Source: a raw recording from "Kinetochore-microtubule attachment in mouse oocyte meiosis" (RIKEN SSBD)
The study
The authors ask how the stability of kinetochore-microtubule attachments is controlled in space and time during meiosis I, looking at Aurora B/C kinase, the phosphatase PP2A-B56, BubR1, Cdk1 and the stretching of bivalents (paired homologous chromosomes).

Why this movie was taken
It is one of a set of recordings of oocytes expressing 3mEGFP-PP2A-B56ε (by the folder name), with or without monastrol, a kinesin-5 inhibitor that hinders bipolar spindle formation. The file name contains "monastrol", but the set mixes conditions and this oocyte's treatment, and any time of drug addition, are not recorded. Left: confocal fluorescence, maximum projection of 25 planes 1 µm apart; green is the fusion, magenta is unnamed and marks chromosomes or kinetochores. Right: transmitted light, middle plane only. Field 30 µm, 0.068 µm per pixel; 45 frames about 15.1 min apart, 0 to 662.7 min; starting stage not recorded. Eleven frames are missing (black). Whole-field jumps are probably re-centring. Images are smoothed, gamma 0.8, with fixed contrast per channel for this movie; a weak channel may be mostly background. Bleaching is uncorrected, and projection hides depth.

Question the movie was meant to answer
Where is PP2A-B56ε in the oocyte over time, and does its signal at the magenta-marked structures change?

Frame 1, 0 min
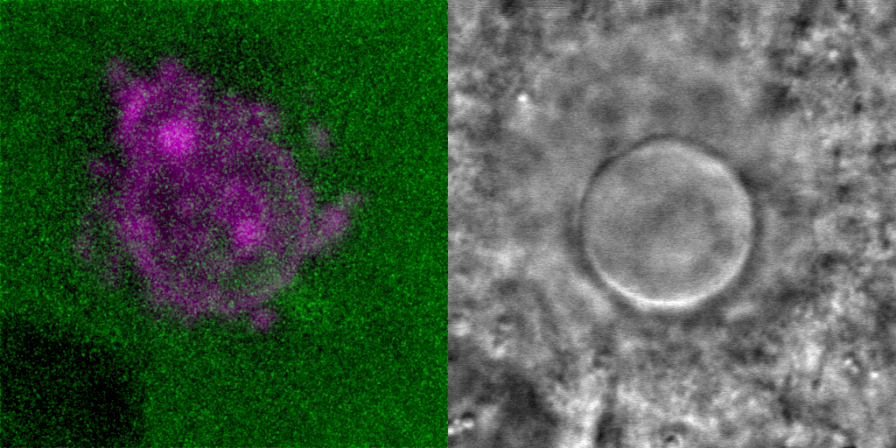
This is a fully grown mouse oocyte, probably still arrested in prophase I, with its germinal vesicle (nucleus) intact. The smooth sphere, about 11 µm across, fits the large, compact nucleolus of these oocytes, and the paler, less granular zone around it is probably nucleoplasm. The magenta marker forms a shell over the sphere, with brighter clumps and short extensions, matching chromatin wrapped around the nucleolus. The clumps may be heterochromatin; individual bivalents and kinetochores cannot be resolved.

When Cdk1 activates, the nuclear envelope and nucleolus normally break down, bivalents condense, and a spindle assembles without centrioles. Aurora B/C phosphorylates kinetochore proteins and destabilises microtubule attachments. PP2A-B56, recruited largely through BubR1, opposes this, so its arrival could help attachments stabilise and bivalents stretch. The experiment asks when and where B56ε joins the chromosomes. If monastrol is present, weakened kinesin-5 should hinder spindle bipolarity and bivalent stretching.

For now, the fusion is weak and diffuse, apparently mostly cytoplasmic. It is lower around the chromatin, suggesting nuclear exclusion, though projection mixes in cytoplasm above and below. No fusion enrichment is evident on the chromatin. The fusion-poor corner is not outside the oocyte, because transmitted light shows cytoplasm-like texture there; a large vacuole or similar body above or below the middle plane probably displaces the cytoplasm.

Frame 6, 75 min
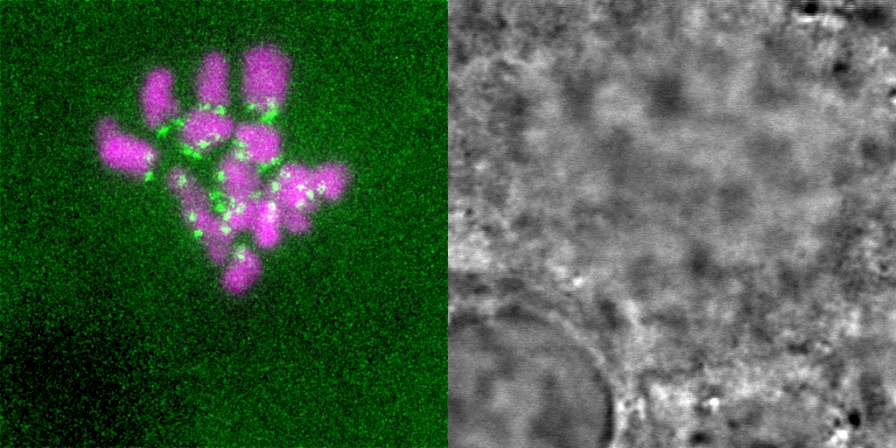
The oocyte has left prophase arrest and entered meiosis I, probably through Cdk1 activation. Its nucleolus and chromatin shell persist through 30 min; by 75 min the nucleolus is gone and the chromatin has condensed into separate rods and ovals, probably bivalents. Diffuse fusion now surrounds them without the earlier exclusion zone, so the nuclear envelope has evidently broken down. The magenta marker fills whole chromosomes, reporting chromatin rather than kinetochores.

PP2A-B56ε has concentrated into small clusters at chromosome ends, where mouse telocentric chromosomes carry their kinetochores. BubR1 probably recruits it, letting the phosphatase oppose Aurora B/C before chromosomes align. The sites on several outer chromosomes face inward, with arms outward. This fits a monopolar spindle under monastrol, but also the early microtubule ball of normal oocytes; microtubules are unlabelled, so this frame cannot decide.

The fusion-poor corner is now clearly a smooth, rounded body about 15 µm across inside the cytoplasm, probably a vacuole.

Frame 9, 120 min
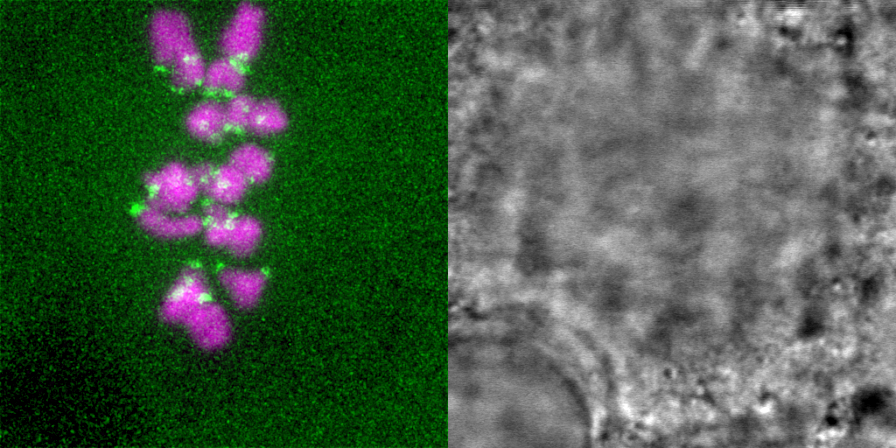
The chromosomes are moving from a scattered cluster into a long, narrow array, the kind of rearrangement expected in prometaphase I. At 105 min a column has formed but a few chromosomes still sit to either side; by 120 min most lie within a band about 10 µm wide and 23 µm long, probably drawn in by motors and growing microtubules. At both ends of the band, arms point outward and PP2A-B56ε clusters face inward, which fits the prometaphase belt known in mouse oocytes, seen edge-on. That slightly weakens a simple monopolar reading, but spindle rotation or a monopole viewed from the side remains possible.

Stable biorientation is not evident. One wedge-shaped bivalent near an end carries its fusion spots on the same inward side, while one curved bivalent has fusion near both ends, perhaps with its homologues' kinetochores separated. PP2A-B56ε remains on kinetochore regions without a clear overall gain or loss, so alignment begins with phosphatase already present.

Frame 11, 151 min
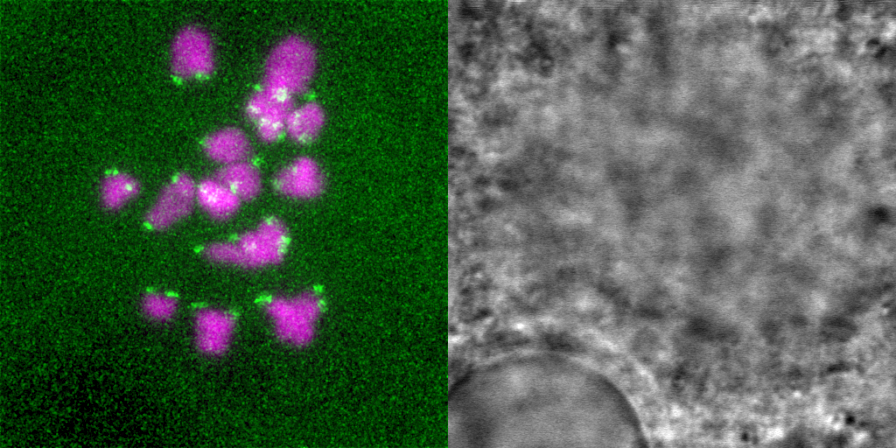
The narrow array has not settled into a stable metaphase plate. The bivalents now spread over about 15 by 22 µm, up from roughly 10 µm wide. The 120 min reading of progressive alignment was therefore too strong; the band may have been a passing arrangement or an edge-on view. With no image at 135 min, chromosome dispersal cannot be separated from spindle rotation.

Several outer bivalents carry their PP2A-B56ε clusters on the side facing the middle of the group, with their chromatin bowing outward. On these bivalents the clusters are often two separate corners, about 2 to 4 µm apart across the array, so the homologues may be pulled partly toward opposite sides as well as inward. A common central pole could turn kinetochores inward, but so could the prometaphase belt, in which chromosomes ride the surface of a still-rounded spindle near its future equator (PMC12457643). Inward-facing kinetochores therefore do not point specifically to monastrol. Other bivalents differ: one rod has fusion at opposite ends, and another shape tapers to a fusion-tipped point, perhaps stretched or overlapping a neighbour.

PP2A-B56ε stays on kinetochore regions without obvious loss, so the phosphatase persists while alignment remains incomplete.

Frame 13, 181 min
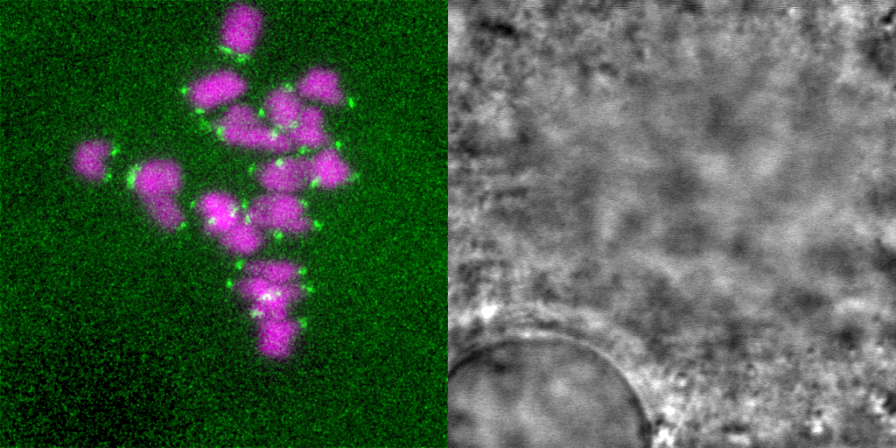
The bivalents are probably beginning to biorient, their homologues drawn toward opposite sides. At 151 min the lowest bivalents were separate, with PP2A-B56ε clusters facing the group. They then drew together, and by 181 min at least two lie stacked side by side with fusion spots at opposite ends, about 5 µm apart, across the length of the array. This shared axis suggests two opposing sources of pull and argues against a single central pole. A rotating group could contribute, and the poles remain unseen.

Alignment is incomplete. The topmost bivalent and one about 12 µm to the side still turn both kinetochore regions inward with chromatin outward, probably awaiting correct attachment or lying beyond a pole. A neighbouring bent bivalent has a large cluster at one end and a small one at the other.

PP2A-B56ε persists at kinetochore regions, its brightest clusters as strong above the local cytoplasm as at 75 min, so early biorientation has not yet been accompanied by loss.

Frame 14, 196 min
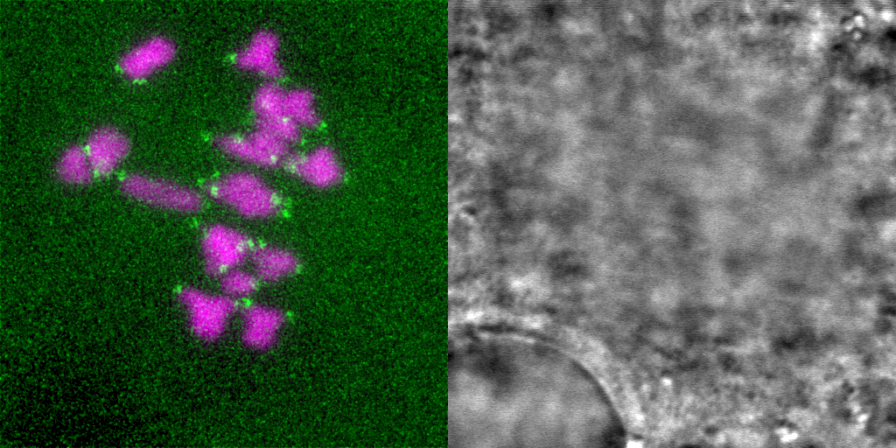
The bivalents are still exchanging positions and orientations, so the biorientation suggested at 181 min has not spread through the set. One bivalent is now a slender rod about 6 µm long, with PP2A-B56ε at one tip and nearby spots at the other. The bivalent next to it, closer to the centre, carries clear fusion clusters at opposite ends on a similar axis. Opposing pulls on homologous kinetochores probably stretch them, which keeps a simple monopole unlikely.

The stacked pair has not persisted: the lowest bivalents are now separate wedges. Each carries fusion at two corners on the side nearer the group, about 3 to 4 µm apart along the same crosswise axis, while its chromatin bows outward. Their homologues may thus be drawn toward opposite sides while lying at the spindle's outer rim. One outlying bivalent instead has both spots close together on its inward side. Attachments are probably still being broken and remade, perhaps by Aurora B/C activity, although rotation of the group could contribute and 15 min gaps prevent following every chromosome.

PP2A-B56ε stays at kinetochore regions of both stretched and inward-facing bivalents, so its presence alone does not mark stable biorientation.

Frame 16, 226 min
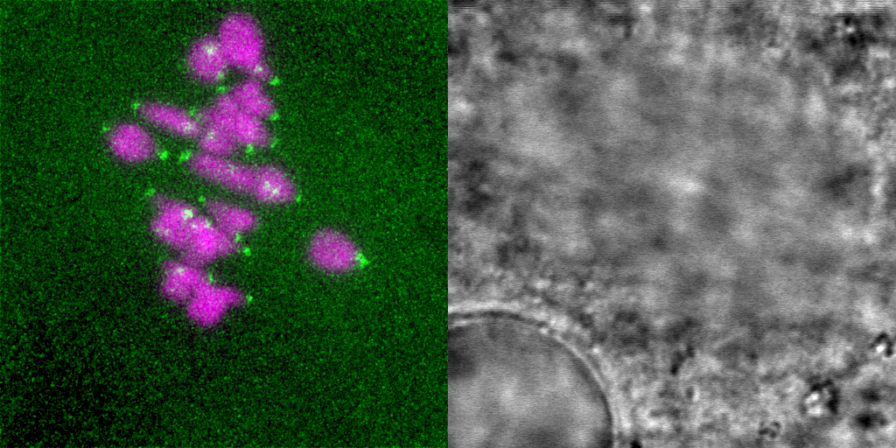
The bivalents are gathering into a more coherent array, and more of them now appear bioriented. At 211 min three bivalents lie outside the main group, with PP2A-B56ε facing it. By 226 min most chromatin occupies a column about 12 µm wide, and several elongated bivalents lie roughly parallel across it. A slender one carries fusion at both ends, as does an oval one beside it, so their homologues are probably pulled toward opposite sides.

Congression is still incomplete. One bivalent sits several micrometres to the side with its PP2A-B56ε cluster facing away from the array. Both homologues are probably attached toward a pole on that side, although its path cannot be traced across the 15 min gaps. This outward orientation argues further against a single central pole, but does not exclude monastrol treatment.

PP2A-B56ε remains at kinetochore regions. The outlier's bright cluster may combine both homologues' kinetochores, so it does not establish greater recruitment per kinetochore.

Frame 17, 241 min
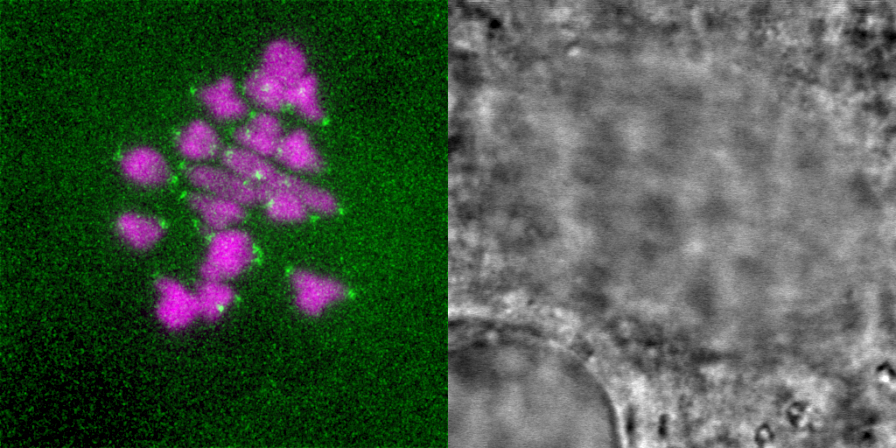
The bivalents are still re-sorting their attachments: the middle ones stay stretched along a shared axis while others loosen around them. At least two slender bivalents overlap at the centre, with PP2A-B56ε near their outer tips, so opposing pulls on homologous kinetochores probably persist there. The oval bivalent at the array's edge also keeps fusion spots on opposite sides, as at 226 min.

The outlier on the other side, if it is the same bivalent, has changed orientation. Its PP2A-B56ε had been on the outward side only; it now has one spot at its outer tip and another at the corner nearer the array. One homologue has perhaps gained a new attachment toward the opposite side, although rotation could also separate the spots in projection. A second off-array bivalent carries visible fusion only on its inward side.

The greater coherence noted at 226 min has not lasted, as the main group has widened to about 15 µm. PP2A-B56ε remains at kinetochore regions, but its clusters are fading: the brightest rise about 30% less above local cytoplasm than from 75 to 181 min, while the diffuse fusion is only slightly lower. Some phosphatase is probably leaving kinetochores as more bivalents come under opposing pull, though projection and bleaching may add a little.

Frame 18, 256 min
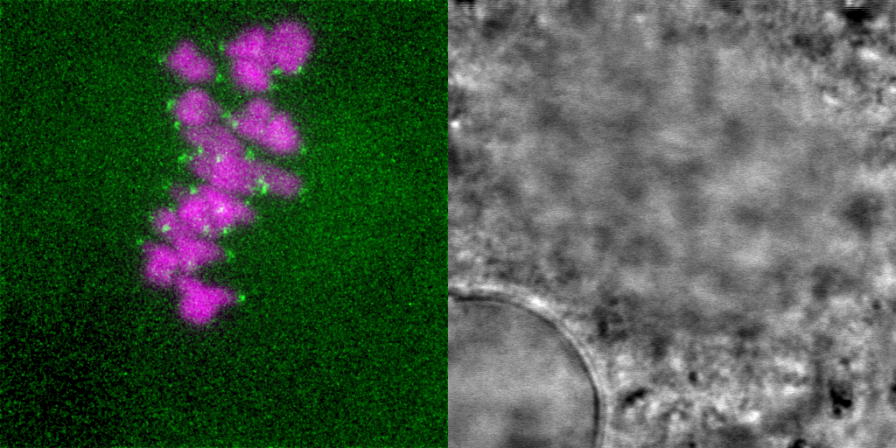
The bivalents have drawn back into a single column, and opposing pulls now seem to act on more of them. The three that lay apart at 241 min are no longer isolated: the whole set spans about 11 µm across, down from roughly 16 µm, and about 20 µm along. Congression is the likely cause, although rotation toward an edge-on view could also narrow the array.

Several bivalents carry PP2A-B56ε on opposite sides along a shared, slightly tilted axis across the column, including the oval near the upper end and the stretched ones in the middle. This fits biorientation on a spindle with two sides. The column's ends lag: the upper cluster has most visible fusion on its inward edge, and the lowest bivalent shows it mainly at one tip.

Similar columns at 120 and 226 min dispersed, so this one need not be stable. PP2A-B56ε stays at kinetochore regions but keeps fading, its brightest clusters now about a third weaker above local cytoplasm than before 190 min while the diffuse fusion holds steady from 241 min. In other work PP2A-B56 binds the kinetochore through BubR1, and checkpoint proteins leave as attachments form (PMC7072534), so better attachment could explain the decline; neither is labelled here.

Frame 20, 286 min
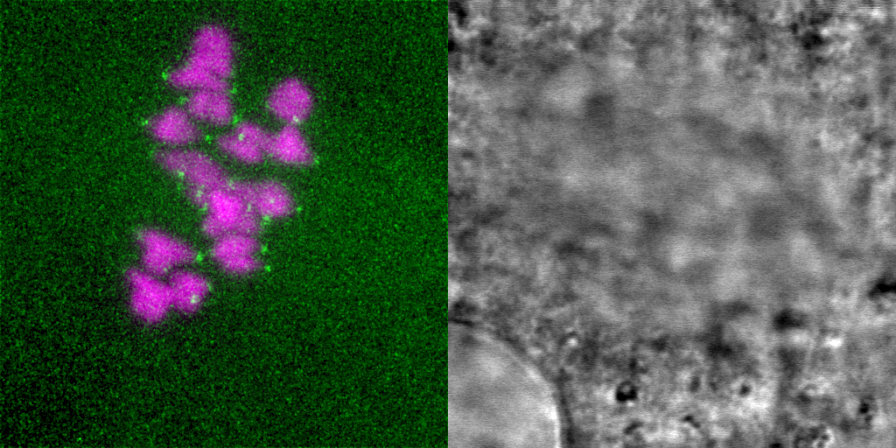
The bivalents have kept the compact array reached at 256 min, still about 12 by 20 µm, so this alignment is lasting better than the earlier columns. It is not seamless: three bivalents at the lower end sit apart from the rest. One is a wedge whose visible PP2A-B56ε lies at its inward tip, as though pulled mainly from that side.

The opposite end looks better bioriented than before. Three neighbouring bivalents there carry fusion spots on opposite sides along a similar axis, as expected if their homologues are pulled apart. The rounded bivalent beside them shows fusion at one end only, and one below the middle carries two spots on the same outward side, suggesting both homologues are attached toward that side.

The spindle has perhaps begun to migrate: the array's centre lay 13 to 14 µm from the vacuole's edge through most of the preceding hours and is now about 15 µm away. In mouse oocytes this movement is driven by actin (PMC6959240), though the vacuole could itself have drifted.

PP2A-B56ε remains at kinetochore regions, but its brightest clusters now stand only about half as far above local cytoplasm as they did up to 181 min. The diffuse fusion has changed much less, so bleaching or depth alone is unlikely to explain the fading, which suggests gradual release before anaphase.

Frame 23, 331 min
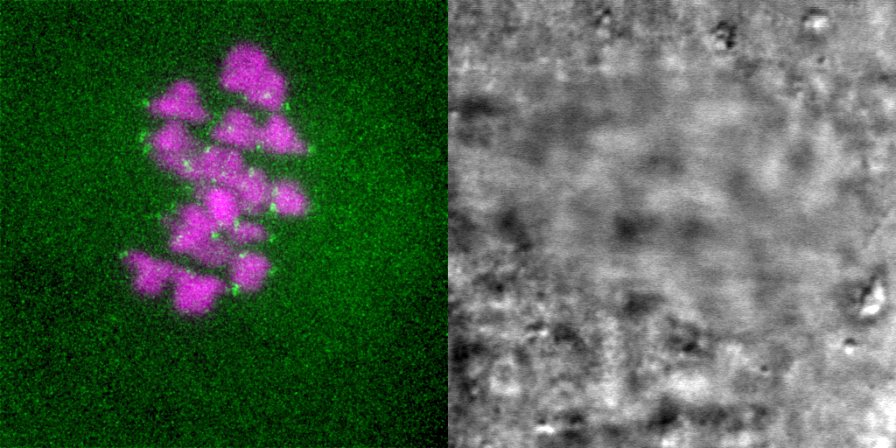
The bivalents now hold a nearly constant array, as expected of a broad metaphase I plate seen edge-on. From 286 to 331 min it stays about 12 µm wide and 19 to 20 µm long, and many of the same bivalents can be recognised in the same places from 301 min onward, whereas earlier frames reshuffled most of them. Small gaps still open and close: the three bivalents apart at 286 min joined the array's end by 301 min, where a slender bivalent about 5 µm long carried PP2A-B56ε at both tips.

A wedge-shaped bivalent at one edge keeps its fusion-bearing tip outward in every frame, and two on the opposite edge carry fusion on their outward sides. These opposed directions suggest pull toward two sides, again arguing against a single central pole; some bivalents may still have both homologues attached to one side. The surrounding granule-poor zone, probably where the spindle excludes organelles, extends beyond both edges.

The array also moves away from the vacuole, from about 15 to 17 µm by 316 min, and the vacuole has left the field by 331 min, as expected if the spindle is migrating toward the cortex.

PP2A-B56ε clusters have levelled off at about half their early strength while the diffuse fusion is back near its early level. The phosphatase is thus reduced at kinetochores, but not lost, while the plate holds.

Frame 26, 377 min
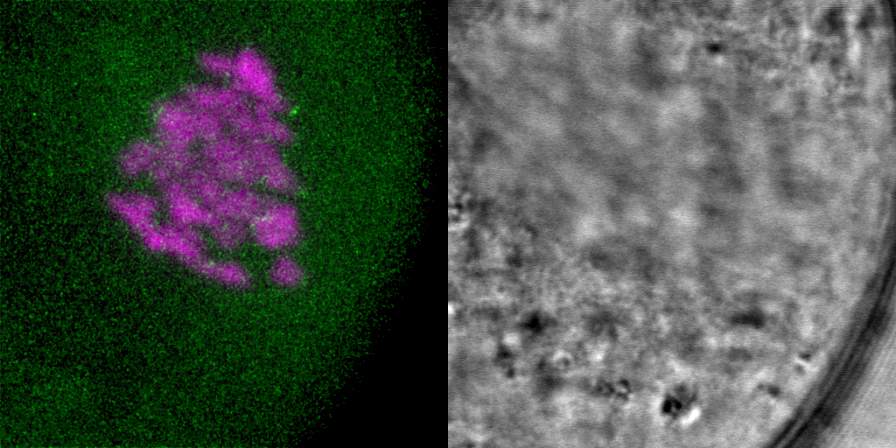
The chromosomes have reorganised abruptly, probably at the start of anaphase I, when separase cuts arm cohesin and homologues part. At 361 min the compact bivalents still formed a column about 10 µm wide, with PP2A-B56ε along both sides, as expected if many were bioriented. By 377 min the chromatin is paler and made of thinner pieces that fill a triangular area about 13 by 16 µm; several at one edge lie end to end as narrow strips. The set could instead have turned so that its chromosomes overlap face-on, and clear separation into two groups is not yet visible.

PP2A-B56ε clusters, already about half their early strength at 361 min, have nearly vanished into the noise. This sharp step on top of the slow decline fits release of the remaining phosphatase as homologues separate. Chromosome edges stay as crisp as before and the diffuse fusion falls by only about a fifth, so defocus or depth explains little of it.

The oocyte's edge had come into the field by 361 min, so the chromosomes now lie closer to the cortex. The spindle has probably migrated there, usually an actin-driven step before polar body extrusion.

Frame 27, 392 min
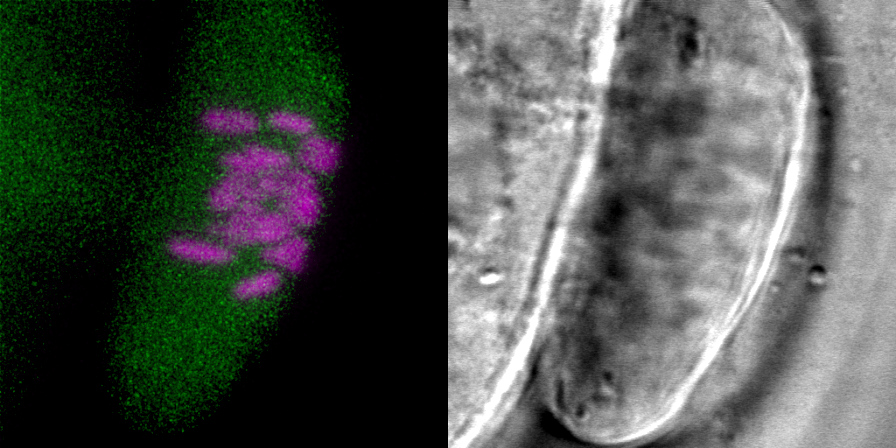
The oocyte has completed anaphase I far enough to push out its first polar body, which confirms the 377 min suspicion of anaphase. A flattened lobe about 13 µm wide and at least 29 µm long, its far end cut off by the field, now lies against the oocyte, separated by a sharp membrane boundary and a fusion-poor gap. No furrow was visible 15 min earlier, so cytokinesis was rapid, probably driven by an actomyosin ring; final abscission cannot be judged.

The chromosomes in view lie inside this lobe as a group of short rods about 12 by 13 µm, probably one set of separated homologues. The set expected in the oocyte lies outside the field, so equal segregation cannot be checked. Extruding a polar body with chromosomes implies a working bipolar spindle by anaphase, arguing against a sustained monastrol block but not earlier treatment followed by washout.

PP2A-B56ε shows no clear clusters even on well-separated chromosomes, while diffuse fusion fills the polar body. This strengthens the case for its release from kinetochore regions around anaphase, though bleaching could contribute.

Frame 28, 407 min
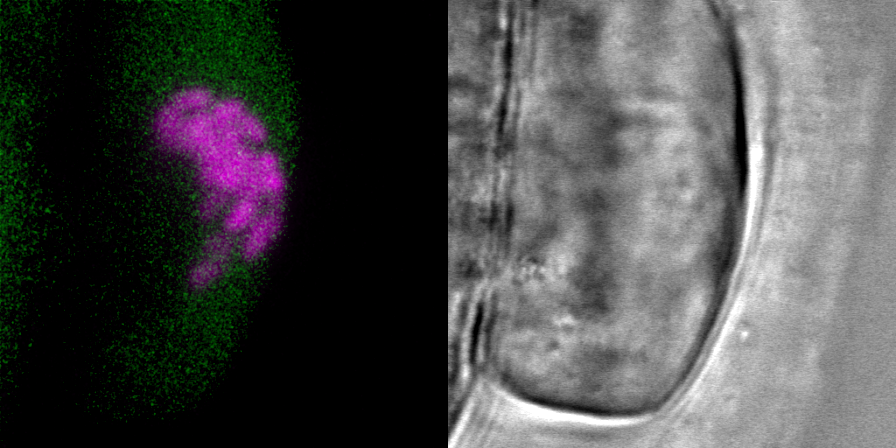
The homologues sent into the polar body have drawn together into one mass, as expected in telophase I when chromosomes cluster at the spindle pole. The separate short rods of 392 min now merge into a crescent about 9 by 13 µm, hugging the outer cortex and hollow toward the oocyte; only its lower end still shows a loosely attached piece. Spindle forces may have packed them, with the far ends of the arms trailing behind. Part of this could be a turn of the set from face-on to edge-on, because projection stacks tilted chromosomes on one another.

The division has held: the lobe remains beside the oocyte across a fusion-poor gap, with no sign of the furrow regressing. Its inner boundary looks less sharp, probably a change of focus rather than membrane loss.

PP2A-B56ε remains diffuse in the cytoplasm, with no clusters on the chromatin, so its loss from kinetochore regions persists past anaphase in this set. The oocyte's own chromosomes remain out of view.

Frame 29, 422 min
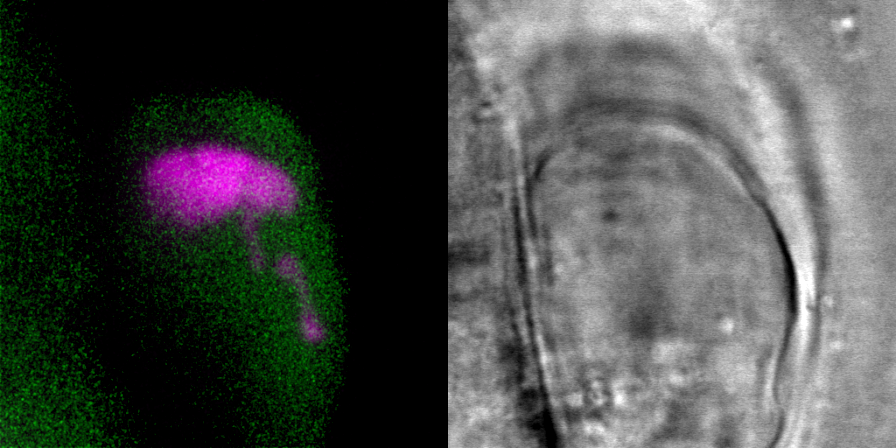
The polar body's chromosomes have compacted further, probably as telophase I clustering completes. The loose crescent is now a smooth, brighter mass about 10 by 5.5 µm, with individual rods no longer resolvable, although a turn toward edge-on could contribute. One part has not joined: thin, faint chromatin strands with small swellings trail about 8 µm from the mass. They may be stretched arms of a lagging chromosome, perhaps the loose piece seen at 407 min. They run along the polar body's outer side rather than toward the oocyte, so this is not clearly an anaphase bridge, and chromosome loss cannot be inferred.

The polar body now shows a domed end and remains bounded by paired membranes beside the oocyte, so division holds. The fusion-poor "gap" noted earlier extends beyond this boundary into the polar body, so the membranes are the better evidence of separation.

PP2A-B56ε stays diffuse, without clusters on the mass or strands, so no re-recruitment is evident.

